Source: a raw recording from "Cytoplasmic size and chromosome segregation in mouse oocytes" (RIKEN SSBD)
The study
The authors halve or double the cytoplasm of mouse oocytes, film controls alongside, and ask whether cytoplasmic size affects the spindle, which forms without centrosomes, and chromosome segregation in meiosis I.

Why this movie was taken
It is one of many live recordings made to compare oocytes of different cytoplasmic size. Whether this one is halved, doubled or control was not recorded, nor was its stage at the first frame. Confocal. Left panel: fluorescence, a maximum projection of 11 planes 4 µm apart, so depth is lost. The archive names no markers: green (EGFP channel) is probably spindle microtubules and magenta (mCherry channel) probably chromosomes, both inferred. Right panel: transmitted light, middle plane only. Each panel is 53 µm wide (0.119 µm per pixel). 200 frames, about 5.03 min apart, 0 to 1000 min from the start of filming; 20 are missing and black. Jumps of the whole field are probably the microscope re-centring. Images are smoothed, gamma 0.8, with one fixed contrast per channel, so a weak channel may show mostly background; bleaching is uncorrected. The file was not chosen for what it shows and may be uneventful.

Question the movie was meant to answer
How do the spindle and chromosomes behave over time in this oocyte, for comparison with oocytes of other cytoplasmic sizes?

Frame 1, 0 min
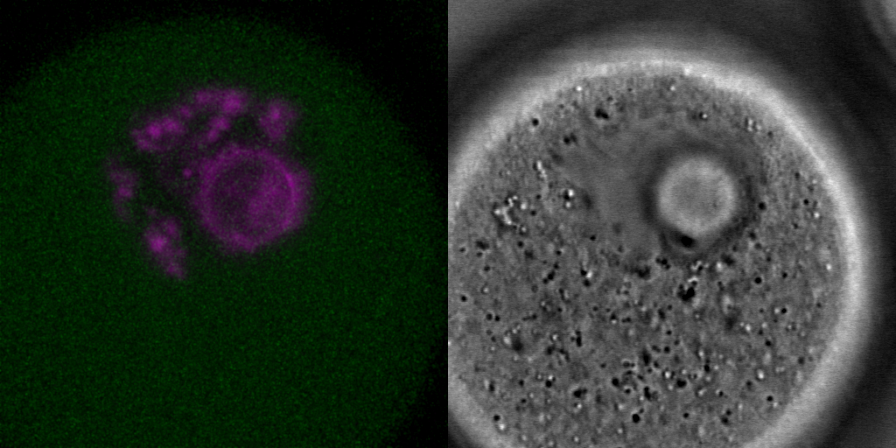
The mouse oocyte has spent its growth arrested in prophase of meiosis I, with paired homologous chromosomes inside a large nucleus, the germinal vesicle. When CDK1 activates, the nuclear envelope breaks down, chromosomes condense and microtubules from many acentrosomal organizing centres sort into a bipolar spindle. In normal maturation the spindle moves to the cortex, homologs separate and a small polar body is expelled. The experiment asks whether the volume of cytoplasm, which supplies tubulin and regulators but also dilutes nuclear signals, alters these steps.

This oocyte is still at, or very near, the germinal vesicle stage. The presumed chromatin marker rings the round nucleolus, about 10 µm across, with further clumps scattered along an arc that probably follows the nuclear periphery. Such a ring is typical of fully grown, largely transcriptionally silent oocytes. Granules are excluded from the zone around the nucleolus, and the presumed microtubule signal is dimmer between the clumps, so the nucleus probably still keeps cytoplasm out, although its envelope is not sharply resolved. That signal is otherwise diffuse, with no spindle or asters visible. The nucleus lies off-centre. The cell looks roughly 50–60 µm wide, small for a full-grown oocyte and perhaps halved, but the plane and cropping leave this uncertain.

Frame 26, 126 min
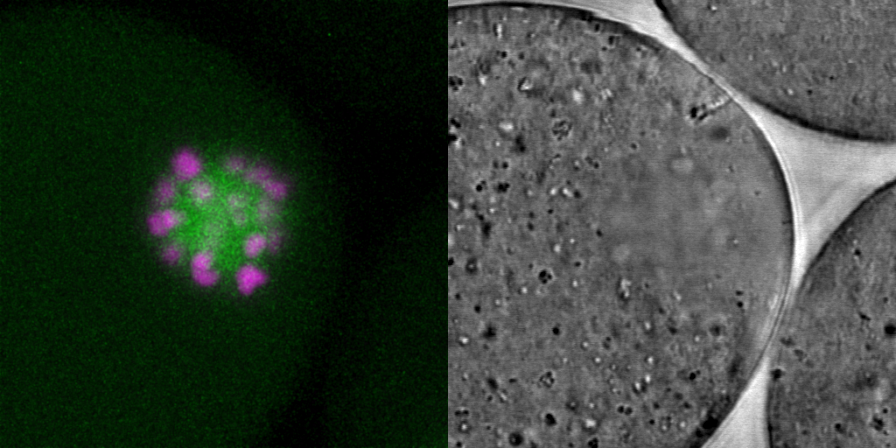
The oocyte has resumed meiosis and is in prometaphase I. Between 5 and 15 min the round nucleolus collapsed and granules filled the nuclear zone, and by 20 min the chromatin had condensed into brighter threads. The germinal vesicle therefore probably broke down then, as expected when CDK1 activates. By 40 min the chromosomes had drawn together and presumed microtubules appeared among them, growing into a mass by 60 min, probably through RanGTP-driven nucleation near chromatin and small acentrosomal organizing centres. From 85 min compact bivalents separated and spread over this ball, and many now ring it, probably pushed outward by microtubules. The ball is about 15 µm across, off-centre in granule-poor cytoplasm, with no clear poles; an end-on view could hide them.

The oocyte has no visible zona pellucida and touches its neighbours directly. It was elongated, with a straight flank, at 20 min and then rounded up, as a naked, soft cell recovering from handling or contact would. Its outline now fits a circle only about 57 µm wide within the imaged depth, which gives no support to a doubled cell, although the widest level may lie outside that depth.

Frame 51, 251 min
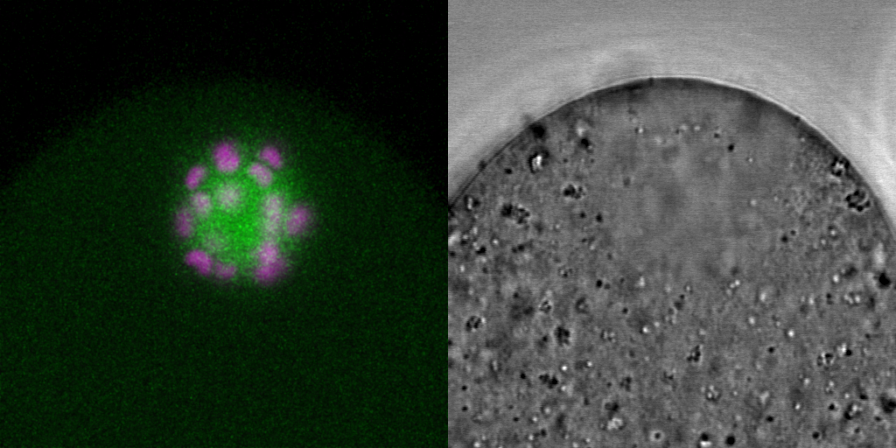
The oocyte stays in prometaphase I, holding its chromosomes on a microtubule ball that strengthens a little without becoming an evident bipolar spindle. Microtubule density rises by about a tenth until 170–200 min and then levels off, while the chromosome-bearing ball stays 16–17 µm across. So the ball gains a little polymer density rather than size, as expected if CDK1 activity, which climbs gradually through prometaphase I in other mouse oocytes (PMC12214816), stabilizes microtubules. The bivalents change positions between frames yet remain mostly at the surface, suggesting continuing microtubule and motor forces, although rotation of the whole ball could contribute. No lasting elongation, opposed poles or metaphase plate appears; about four hours after probable nuclear breakdown, that is a late but not abnormal ball stage.

The ball's centre lies about 15 µm from the nearest cortex in projection, and its microtubule edge about 8 µm. That is slightly deeper than at 126 min, so cortical migration has not begun. The cell's curvature gives a width of 60–65 µm at the imaged levels, which fits a halved or a small control oocyte better than a doubled one, although the widest level may be missed.

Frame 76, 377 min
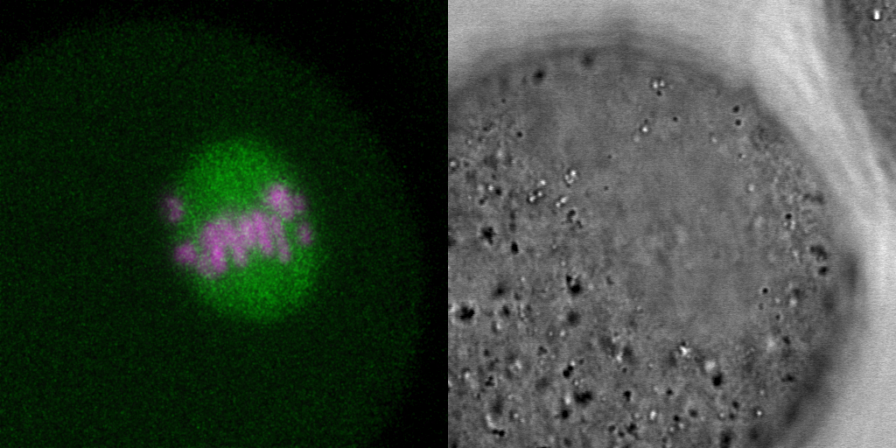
The oocyte turns its microtubule ball into a bipolar spindle and gathers its bivalents near the equator, moving from prometaphase I toward metaphase I. The ball is still round at 271 min, but by 312 min it is elongated, with bivalents scattered along its flanks. In other mouse oocytes, kinesin-5 slides antiparallel microtubules apart while small organizing centres sort to the poles, and the same probably happens here.

Bivalents then draw inward. Two still lie near one pole at 337 min, a loose band forms by 357 min, and now an uneven plate crosses a barrel with broad poles. Chromokinesins, CENP-E and increasingly stable kinetochore attachments probably drive this congression. Bivalents at the plate's edges suggest alignment is incomplete.

The spindle reaches about 25 µm, then appears nearer 22 µm as its axis swings by some 40°; tilt or rotation of the whole cell could explain both. It remains roughly 10 µm from the nearest cortex, so migration is not evident.

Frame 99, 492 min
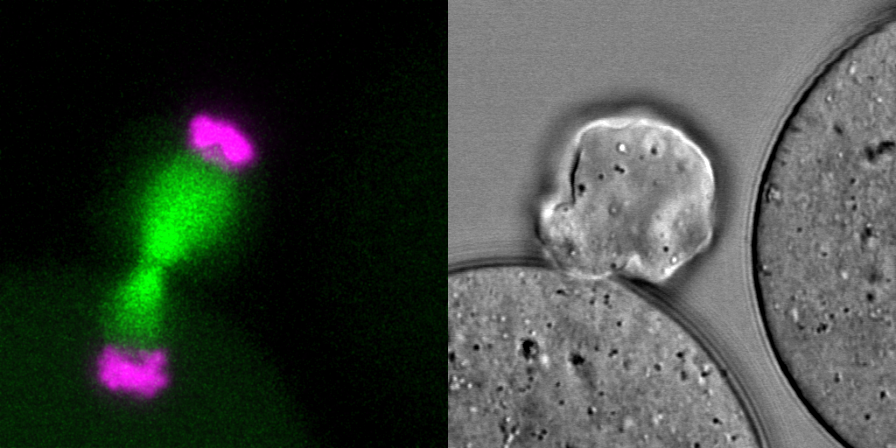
The oocyte completes alignment, enters anaphase I between 447 and 452 min and is already bulging out its first polar body by 457 min. Stragglers still lie off the plate at 397 min but join a tighter one by 417 min; the chromosomes still form one group at the equator at 447 min, only looser. APC/C then probably destroys securin and cyclin B, freeing separase to cleave arm cohesin and release the homologs. At 452 min two sets lie about 12 µm apart with two chromosomes between them. By 457 min the sets are 21 µm apart and the midzone is clear, with a chromosome trailing just behind a set, so any lag was brief, although number and ploidy cannot be read from this projection.

The spindle reorients and lengthens to about 26 µm as one pole reaches the cortex at 452 min, making its approach late and short; whole-cell rotation may contribute. Five minutes later the cortex over this pole balloons in two lobes, probably where contractile cortex presses cytoplasm outward. The lobes resolve into a single, roughly 20 µm polar body, while the sets compact and reach about 29 µm apart. Actomyosin probably pinches the microtubules into a waist. The midzone narrows and brightens at each recorded step from 457 to 472 min, so antiparallel bundling explains the brightening better than a focus change.

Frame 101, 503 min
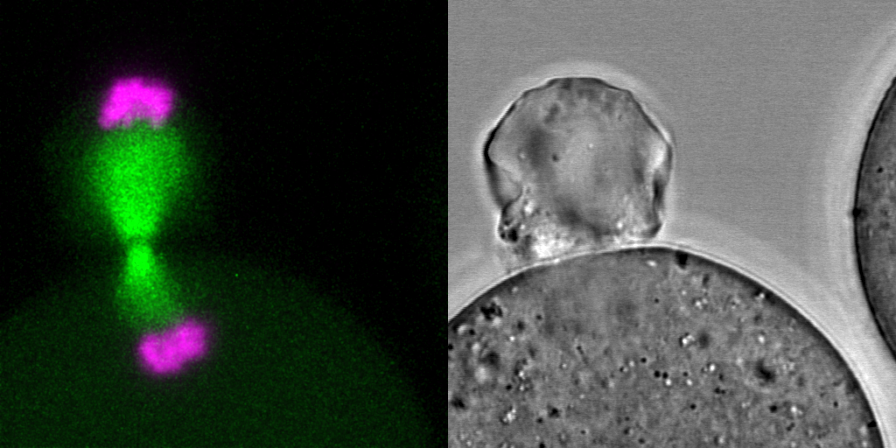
The oocyte is in late cytokinesis of meiosis I, with its central spindle now tightening into a midbody rather than lengthening further. The homolog sets stay about 29 µm apart, so anaphase separation has probably ended. At the junction with the polar body, the presumed microtubules narrow to about 3 µm and a dim band crosses the waist. Such a band is typical of a midbody, where packed cross-linkers such as PRC1 can exclude markers. Since the bright flanks persist, bundling becomes a better explanation than a brief focus change. Closure of the cytoplasmic bridge is not resolved.

Both half-spindles still run from the waist to their chromosomes. Their signal is weaker near the chromosomes than at the waist, much as it was ten minutes ago, so microtubules are concentrated in the overlap zone and neither half is visibly coming apart yet. Both chromosome sets remain compact, with no stragglers and no visible decondensation, as expected if CDK1 activity returns for meiosis II without an interphase.

The spindle axis turns by about 30° but keeps its bend at the waist, and the polar body turns with it, so the whole cell has probably rotated.

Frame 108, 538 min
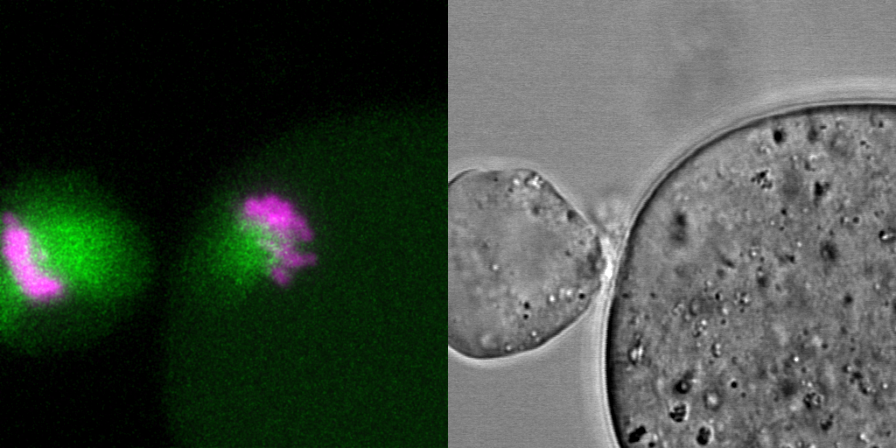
The oocyte dismantles its midbody and starts to rebuild a spindle for meiosis II. The microtubule bridge thins to a thread about 2 µm wide by 523 min, leaves only a faint trace at 533 min and is gone at 538 min. Both chromosome sets stay in view about 30 µm apart, so loss of focus is unlikely. Cytokinesis is therefore probably near its end, but losing microtubules does not prove that the membranes have sealed.

The oocyte's half-spindle still reaches from waist to chromosomes at 523 min. Its microtubules then withdraw toward the chromosomes, whose compact cluster loosens from about 9 to 11 µm, with separate arms and microtubules among them by 538 min. Returning CDK1 activity and chromatin-driven nucleation would explain this without an interphase.

The polar body smooths its angular outline, and its microtubules spread into a rounder, more diffuse mass, while its chromosomes stay condensed. The oocyte and polar body keep rotating together.

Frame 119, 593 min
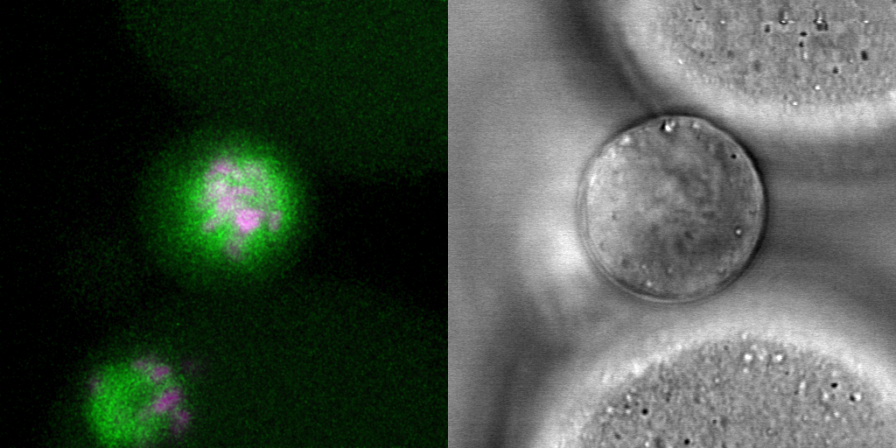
The oocyte rebuilds a spindle and enters a prometaphase II-like state, much faster than it made its first bipolar spindle. Microtubules fill the chromosome cluster by 548 min and form an elongated array, roughly 18–20 µm long, by 558–563 min. Condensed chromosomes line its flanks and ends without a plate, so alignment has not yet followed. Microtubules retained from anaphase, persistent organizing centres and high CDK1 activity probably spare it the long ball stage of meiosis I. In other mouse oocytes, upregulated cytoplasmic factors including PRC1 let meiosis II spindles become bipolar without kinetochores (PMC7253481). The array stays near the cortex.

The polar body appears to do the same: its compact chromosome plate breaks into separate clumps over a microtubule mass by 548–558 min, with no visible nucleus. A turned view contributes, but the separate clumps support real spreading. At about 22 µm, this polar body probably inherited enough cytoplasm to sustain assembly.

The oocyte's spindle leaves view after 583 min as the field follows the polar body, although the oocyte itself stays in view against it. A second small cell with microtubules and chromosomes comes into view beside it from about 568 min, probably a neighbour's polar body. The chromosome-bearing array at 593 min lies in another large cell that has just entered the field, so it belongs to a neighbouring oocyte and says nothing about this one.

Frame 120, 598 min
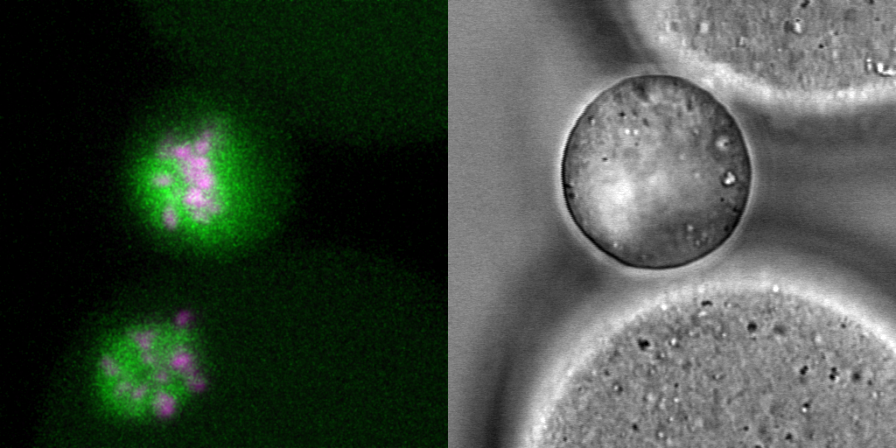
The polar body remains in a prometaphase-like state, with condensed chromosomes on a microtubule mass and no visible nucleus. Its chromosomes go from scattered clumps to a compact, elongated group about 10 µm long, with a few left outside. Congression could contribute, but the array has also moved off-centre and the granules have shifted within five minutes, so rotation or a new focal level probably explains much of this. At about 22 µm, with a smooth margin and no blebbing, it shows no sign of degeneration.

In the neighbouring oocyte, chromosomes seen on one flank now spread over the face of a roughly 12 µm microtubule ball, which suggests that this array also turned. It is not this oocyte's own meiosis II spindle, because the parent oocyte can be followed on the polar body's other side. Neither array shows anaphase.

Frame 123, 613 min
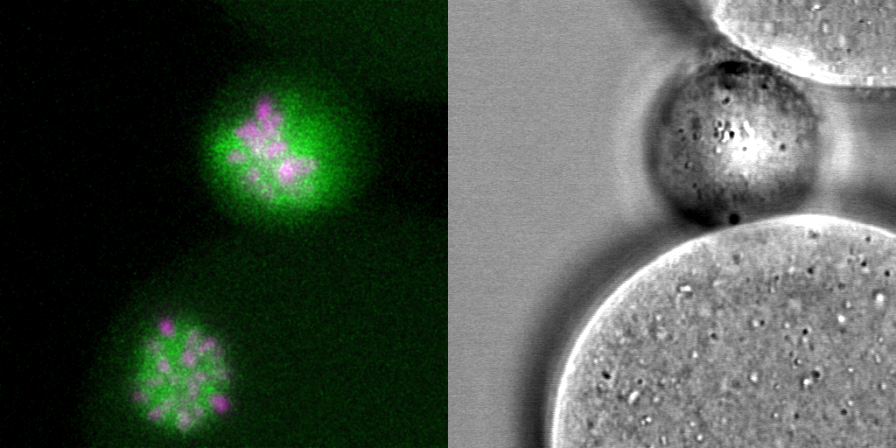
Neither array shows clear progress in meiosis over these 15 minutes; both keep condensed chromosomes and show no plate from these angles.

The polar body keeps its chromosomes on a microtubule mass, still without a visible nucleus. They appear as a cluster with one outlier at 603 min, an oblique band at 608 min and a branched group by 613 min. Its granules are rearranged at every step, so the cell is probably rolling, and the band is not good evidence of congression. Its edge blurs as the large cells sharpen, so its slightly narrower appearance and darker margin are probably focus effects rather than shrinkage or degeneration.

In the neighbouring oocyte, condensed chromosomes remain spread over a 12–13 µm microtubule ball, some at its rim, close to the cortex in projection. The persistent face-on pattern fits either a spindle seen end-on or a true prometaphase ball. Its cortical position would suit a meiosis II spindle, which suggests that the neighbour is at a stage similar to this oocyte's.

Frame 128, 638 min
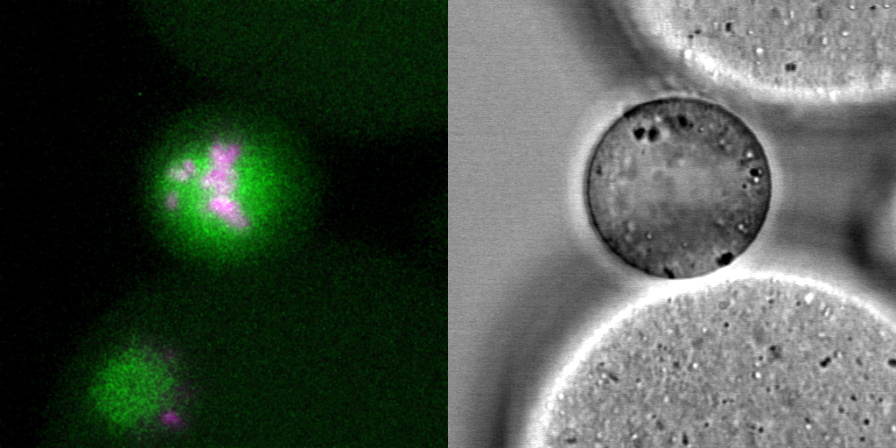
The polar body remains arrested-looking in a prometaphase-like state, with condensed chromosomes, no visible nucleus and no clear bipolar spindle. Its chromosomes pass from a cluster with an outlier to a broad spread, then to a compact group, and finally to a short bar with a few left to one side. Granules rearrange at each step, so rolling explains this better than congression. Its margin returns sharp, smooth and about 22 µm across, supporting my view that the earlier narrowing was a focus effect.

In the neighbouring oocyte, condensed chromosomes keep nearly the same face-on spread until 628 min, then appear only along one side, leaving a chromosome-free microtubule region about 10 µm wide by 638 min. They have probably left the imaged depth as the focus follows the polar body or the cell turns, rather than been lost. A bare microtubule end suggests a spindle pole seen nearly end-on. The earlier spread could then have been a metaphase plate seen face-on.

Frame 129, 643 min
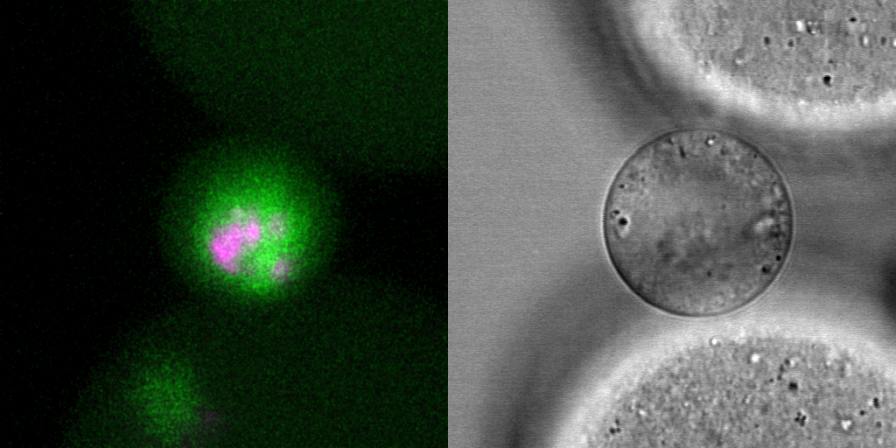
The polar body stays in its prometaphase-like state, and most of this change is probably the cell rolling again. Its chromosomes remain condensed, with no visible nucleus. At 638 min a short bar had a few chromosomes to one side; now a compact group about 8 µm long has at least two on its opposite side, with microtubules between them. The granules are rearranged too, so a turn could produce this reversal without chromosomes crossing the spindle. The recurring outliers suggest alignment is incomplete, although a plate seen obliquely with some chromosomes at other depths could look similar. No separating sets indicate anaphase. The smooth, 22–23 µm cell shows no degeneration.

In the lower cell, the microtubule array dims and its last visible chromosomes nearly vanish. Both signals fade together as the field shifts, so the array is probably leaving the imaged depth, with little reason to infer disassembly. This is consistent with the earlier view of a spindle's pole end, but does not prove it.

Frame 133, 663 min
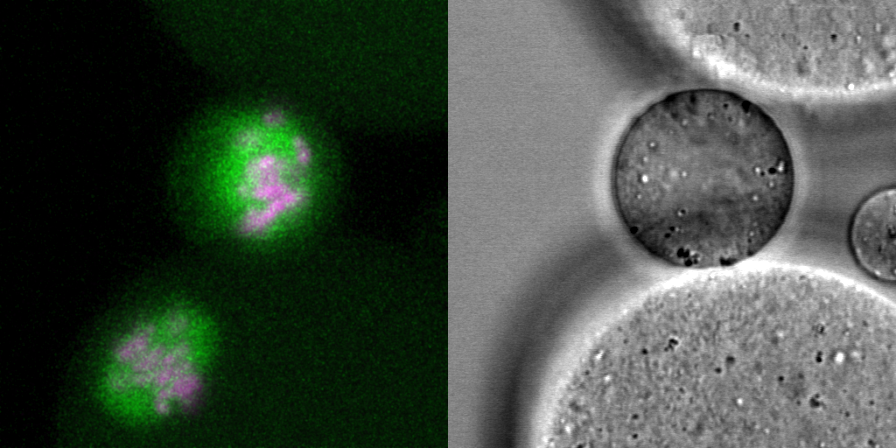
The polar body remains in a prometaphase-like state, and its chromosomes now look more clearly unaligned. The compact group seen at 643 min opens into separate clumps by 648–653 min, then forms an angular chain with several outliers at 658–663 min, spanning up to about 14 µm. Rolling still changes the view, as the granules show, but outliers persist in successive orientations, so poor alignment is more likely than a neat plate seen obliquely. Weak or unstable kinetochore attachments probably contribute. No paired sets indicate anaphase, and no nucleus is visible.

The neighbouring oocyte's array had indeed left the imaged depth rather than disassembled: its chromosomes reappear, first along one side and then as a broad oblique band. Microtubules extend beyond both faces of this band in an array about 17 µm long, which suggests a bipolar spindle with a tilted, perhaps loose, metaphase plate. A roughly 10 µm cell coming into view beside the polar body shows no chromosomes and no microtubule mass, so it is probably a fragment of cytoplasm.

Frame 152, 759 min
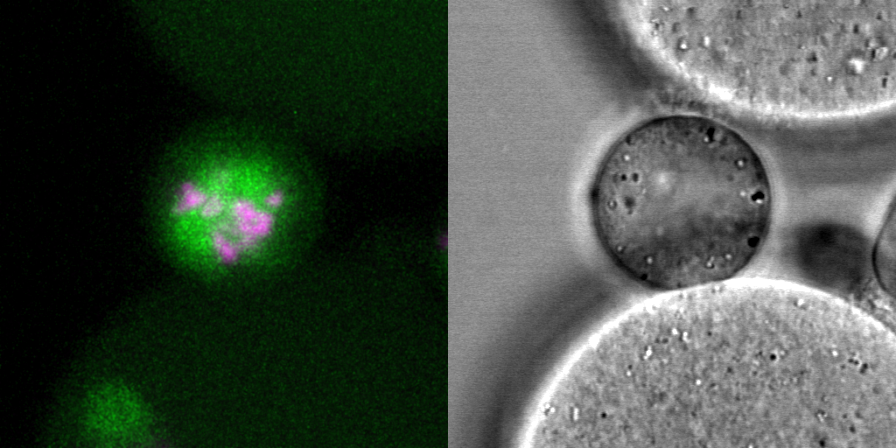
The neighbouring oocyte's array now reads as a metaphase II spindle. When it turns side-on at 678 min, its chromosomes cross the middle of a barrel about 19 µm long, with microtubules reaching to both broad poles and the long axis roughly along the nearby cortex. This confirms the tilted plate suspected earlier. The spindle shows no anaphase through 749 min, as expected if Emi2 restrains APC/C in meiosis II arrest. By 759 min only one end remains in view because the field has shifted. It shows what an oocyte in the same dish can build, but it is not the spindle of the oocyte followed here.

The polar body remains condensed and without a visible nucleus, but does not maintain such a plate. Its chromosomes form a loose band 16–18 µm long at 673–683 min, appear clustered at 714 min, then lie in several clumps across about 12 µm by 759 min. Its microtubule mass stays short throughout, about 12–15 µm in its dense part. Rolling changes the view, yet recurring outliers favour unstable alignment. The irregular clumps do not form the two opposed sets of anaphase, and the smooth, 21 µm cell is not visibly degenerating.

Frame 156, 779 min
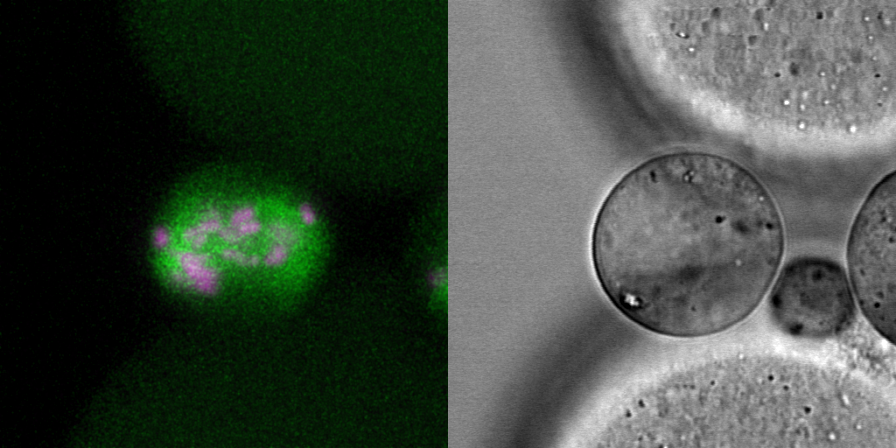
The polar body now shows a distinctly elongated microtubule array, about 20 µm long, with its chromosomes condensed but scattered along it, no plate and no visible nucleus. Clumps spanning about 12 µm at 759 min become a long chain with outliers by 764–769 min, and by 779 min they spread over some 17–19 µm, the outermost two near opposite cell edges. The array changes from about 13 to 19 µm in one five-minute step and then swings while the granules rearrange, so a side-on view explains the suddenness. Yet no view in the previous two and a half hours was this long despite the rolling, so real elongation toward bipolarity may have contributed. Chromosomes lie throughout its length, so unaligned chromosomes fit better than anaphase's two opposed sets. Weak kinetochore attachments or poorly focused poles are likely causes. The microtubules nearly fill this smooth, roughly 22 µm cell, so its size may limit further spreading.

The neighbouring oocyte's remaining spindle end disappears as focus shifts, giving no evidence of disassembly. A 9–10 µm neighbouring cell sharpens yet shows neither marker, so it may be an anucleate fragment. A larger cell beyond it shows both at the edge, perhaps another polar body.

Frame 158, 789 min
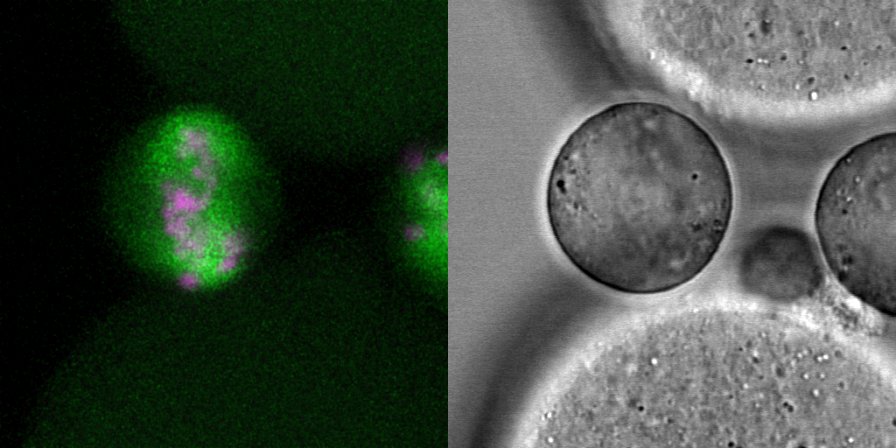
The polar body keeps its condensed chromosomes spread along its microtubule array, and most of the change is the whole cell rolling. The array turns by roughly 80° in ten minutes, and granules swing the same way, so a spindle moving within still cytoplasm is unlikely. Through this turn, the outermost chromosome and the bar-shaped clump beside it stay near the same array end, where microtubules are brightest, probably a broad pole. This supports stable misplacement there rather than a chance overlap in one view. At the other end, the outlier is no longer distinct by 789 min; depth could hide it, so it does not show congression. The remaining chromosomes form a chain about 18 µm long. A very wide plate seen edge-on is possible, but no clear poles flank it. No anaphase or nucleus appears.

The larger neighbouring small cell now shows several chromosome clumps around a microtubule mass, strengthening the idea that it is another polar body. The smaller one still lacks both markers.

